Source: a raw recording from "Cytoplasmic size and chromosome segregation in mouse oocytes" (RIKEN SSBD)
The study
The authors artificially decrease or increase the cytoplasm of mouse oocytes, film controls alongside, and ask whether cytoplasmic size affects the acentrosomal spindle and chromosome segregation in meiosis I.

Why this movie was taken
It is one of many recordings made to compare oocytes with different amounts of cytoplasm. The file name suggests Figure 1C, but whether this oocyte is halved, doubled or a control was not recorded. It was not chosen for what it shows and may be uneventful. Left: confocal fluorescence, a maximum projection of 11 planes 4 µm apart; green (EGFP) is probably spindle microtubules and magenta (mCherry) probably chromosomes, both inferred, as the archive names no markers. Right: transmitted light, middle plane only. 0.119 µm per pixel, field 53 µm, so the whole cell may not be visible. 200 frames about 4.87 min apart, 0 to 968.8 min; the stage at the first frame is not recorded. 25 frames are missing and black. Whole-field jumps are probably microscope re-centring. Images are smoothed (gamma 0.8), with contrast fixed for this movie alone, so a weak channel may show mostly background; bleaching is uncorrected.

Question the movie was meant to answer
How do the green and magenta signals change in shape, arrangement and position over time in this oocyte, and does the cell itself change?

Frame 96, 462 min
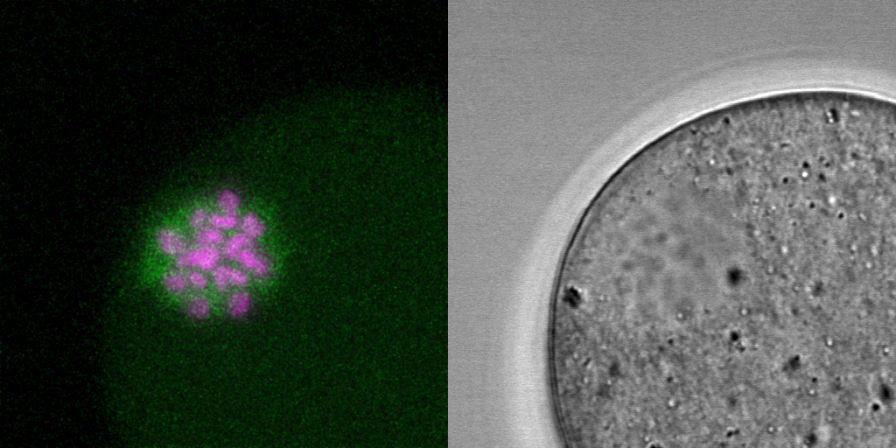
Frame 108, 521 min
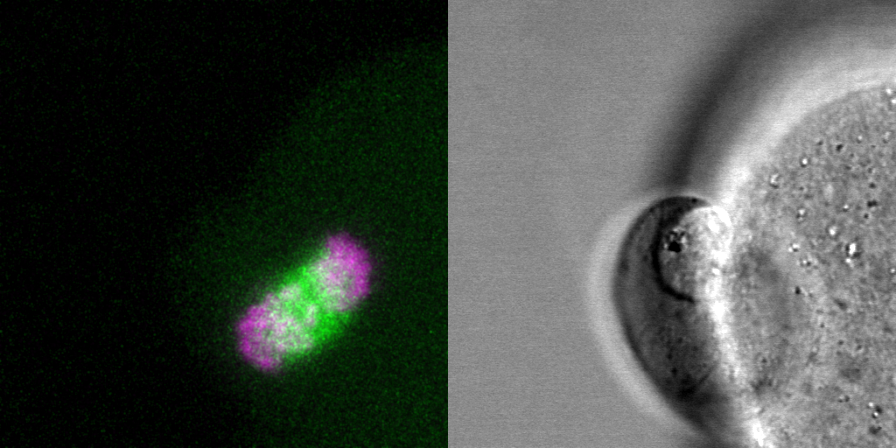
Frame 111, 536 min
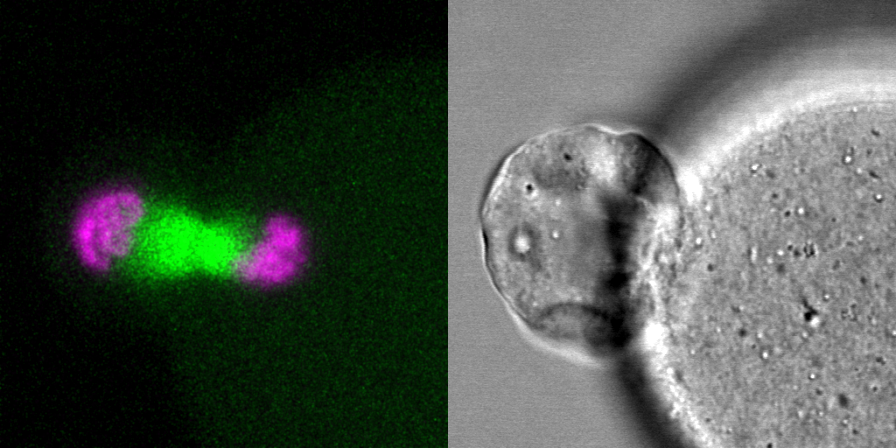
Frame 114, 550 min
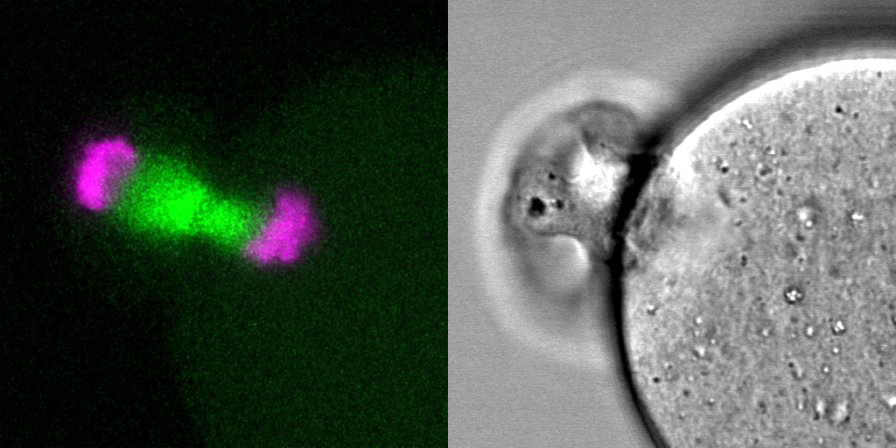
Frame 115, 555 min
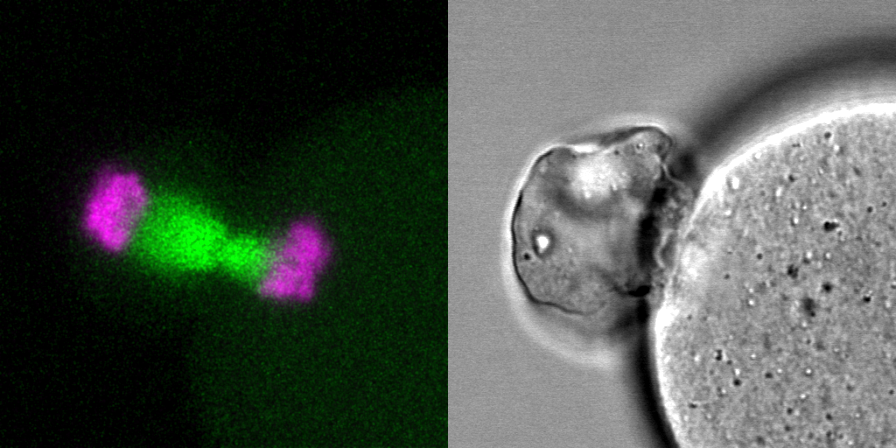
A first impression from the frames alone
Spindle reorients and reaches the cortex after homologue separation starts, rather than migrating pole-first beforehand. Seen: at 497 min the bivalents still form an end-on disc about 10–11 µm beneath the visible cortex, so the spindle lies along the view axis. Homologues separate by 511 min. At 521 min the spindle lies obliquely, and by 526 min it points through the cortex with one set in the bulge. Known: mouse meiosis I spindles usually move along their long axis and place one pole near the cortex before anaphase. Inference: the final approach and turn may be driven by anaphase elongation, or by asymmetric force from the contracting cortex. A small cell may need little earlier migration. Rolling of the whole oocyte could account for part of the swing, but it cannot put one set inside the bulge.

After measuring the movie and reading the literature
Egg spindle lies sideways, then turns during division
In this mouse egg the first meiotic spindle lay side-on beneath the cell surface for at least an hour and a half and was side-on again as the chromosome pairs began to separate, and only then swung end-on into the budding polar body, a route already published for mouse eggs.

First, what could not be tested. The z-stacks are not available, so no true 3D angle or pole-to-cortex distance can be given, and granule matching could not measure cell rolling. The treatment of this oocyte is unrecorded, and no force was perturbed.

A mouse meiosis I spindle usually brings one pole to the cortex before anaphase (established knowledge). The first reader proposed that here the turn, and arrival at the cortex, follow the start of separation. The turn does; the arrival does not.

From 263 to 346 min the spindle lies in the plane of view. In 16 of 16 readable frames its axis is 81-89 degrees from the cell radius, whatever radius between 28 and 31 um is assumed (80 or more throughout). Poles lie 6-9.5 um and plate 11-12 um deep, so the spindle is already close to the cortex, side-on. From about 360 to 502 min it tilts out of the plane. Projected angles then scatter from 11 to 85 degrees and one computed pole comes within 3.1 um; a pole-first tilt cannot be excluded here. At 506 min it is side-on again (85-90 degrees), with chromatin stretching along the axis and no visible bulge. At 511 min resolved sets and bulge appear together. By 526-545 min the axis is 1-20 degrees from the radius and one set is in the bulge. The circle rests on little outline by then, but the set inside the bulge is seen directly.

Could projection create this? It can distort the path: the gap between sets shrinks at 521 min, and the bulge at 516 min lies inside the outline, so tilting, rolling or refocusing contributes. It cannot easily make both poles appear side-on in plane, nor place a set in the bulge. The measure also finds pole-first spindles in L9 (2 and 14 degrees).

Of three other movies, only L35 has an anaphase, and it agrees: 72-75 degrees while the sets part, then two lobes with a cleft, then one set in one bulge. That makes 2 of 2 anaphases. L35 may be a larger cell, but its fitted radius drifts from 30 to 41 um, so this argues only weakly against small size as the reason.

The best reading is a parallel-spindle anaphase I resolved by rotation into a protrusion (about 80%). The cause is untested. Wei and colleagues describe non-perpendicular cortical spindles in untreated oocytes, with one pole anchored after onset and then protrusion (n = 13), and cite an earlier report of 90-degree rotation. The two-lobe rotation is well known in meiosis II. The source's full text was not reachable. What remains open is only whether cytoplasmic volume changes how often this route is taken.

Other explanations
1. Whole-cell rolling explains the swing. For: at 516 min the bulge lies inside the cell outline though it was at the edge at 511 and 521; the polar body leaves view between 638 and 657 min. Some rolling or refocusing is likely. Against: a rigid roll cannot change the true angle to the local radius or move one set into the bulge. It can change the projected angle, so the projected path alone is not proof. Granule matching could not measure it: control 0.87, successive frames 0.13-0.27, unrelated frames 0.15. As full explanation: 5%.
2. Pole-first along the view axis before anaphase. For: the spindle is tilted from about 360 to 502 min and computed pole depths reach 3.1 um. Against: side-on before (16 of 16 frames) and at 506 min; the crisp transmitted-light edge at about the projected radius suggests a plate near the equator, whereas a touching pole would need about 12-13 um offset (inference; transmitted light is a weak depth guide). 12%.
3. Small size causes the side-on route. For: fitted radius 29-30 um, compatible with a halved oocyte (treatment not recorded). Against: untreated full-size oocytes do it in print, and L35 does it with fitted radius 36-41 um in frames 74-81. But L35 fits use a short arc and gave 30.5-34 um in frames 61-71, so its larger size is not secure. Untested; 15% as a contributing factor.
4. Fitting artefact. Against: the same measure finds pole-first spindles in L9 (axis 2 and 14 deg, pole 5.1 um deep, frames 73 and 85; 1 deg at frame 169), and side-on at frame 121 (84 deg), so it reports both. 3%.

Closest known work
Nearest: PMC6168559 (Wei 2018, opened). Same: untreated mouse MI oocytes with cortical, non-perpendicular (>10 deg) spindles enter anaphase; when one pole becomes anchored after onset, spindle migration and protrusion follow and division is asymmetric (n = 13, Fig. 8f, Movie 33, from text and caption; figure not viewed). Midzone-to-cortex distance 7.1 um for non-perpendicular spindles (n = 14); plate centre here 7.9-9.4 um at 502-506 min. It cites Elbaz 2010 (not opened) for a parallel MI spindle rotating 90 deg after anaphase. Differs: most of its oocytes are perpendicular; cell size not altered.
PMC8448345 (opened): MII; parallel spindle, two protrusions, rotation. Same geometry, other division.
PMC3179692 (opened): MII; cap protrusion and unilateral midzone furrow turn the spindle, like the lobes and cleft in L35.
PMC7341875 (opened for orientation words): post-anaphase speed-up in MI; no rotation passage found.
Left as new: only a possible effect of cytoplasmic volume on how often this route is taken, which is untested.

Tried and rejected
Granule matching to measure rolling: control worked, frames 5 min apart are uncorrelated. Free circle fits after the bulge forms: 16-26 um radii, meaningless; replaced by fixed radius with a 28-31 um sensitivity test. The free fits gave 22 and 27 deg at 521 and 526 min against 36 and 6 deg with fixed radius, so single-frame angles there are rough. Green axis in tilted frames (about 360-502 min): unstable, not used. L35 circle fits from frame 83: failed, pictures only.

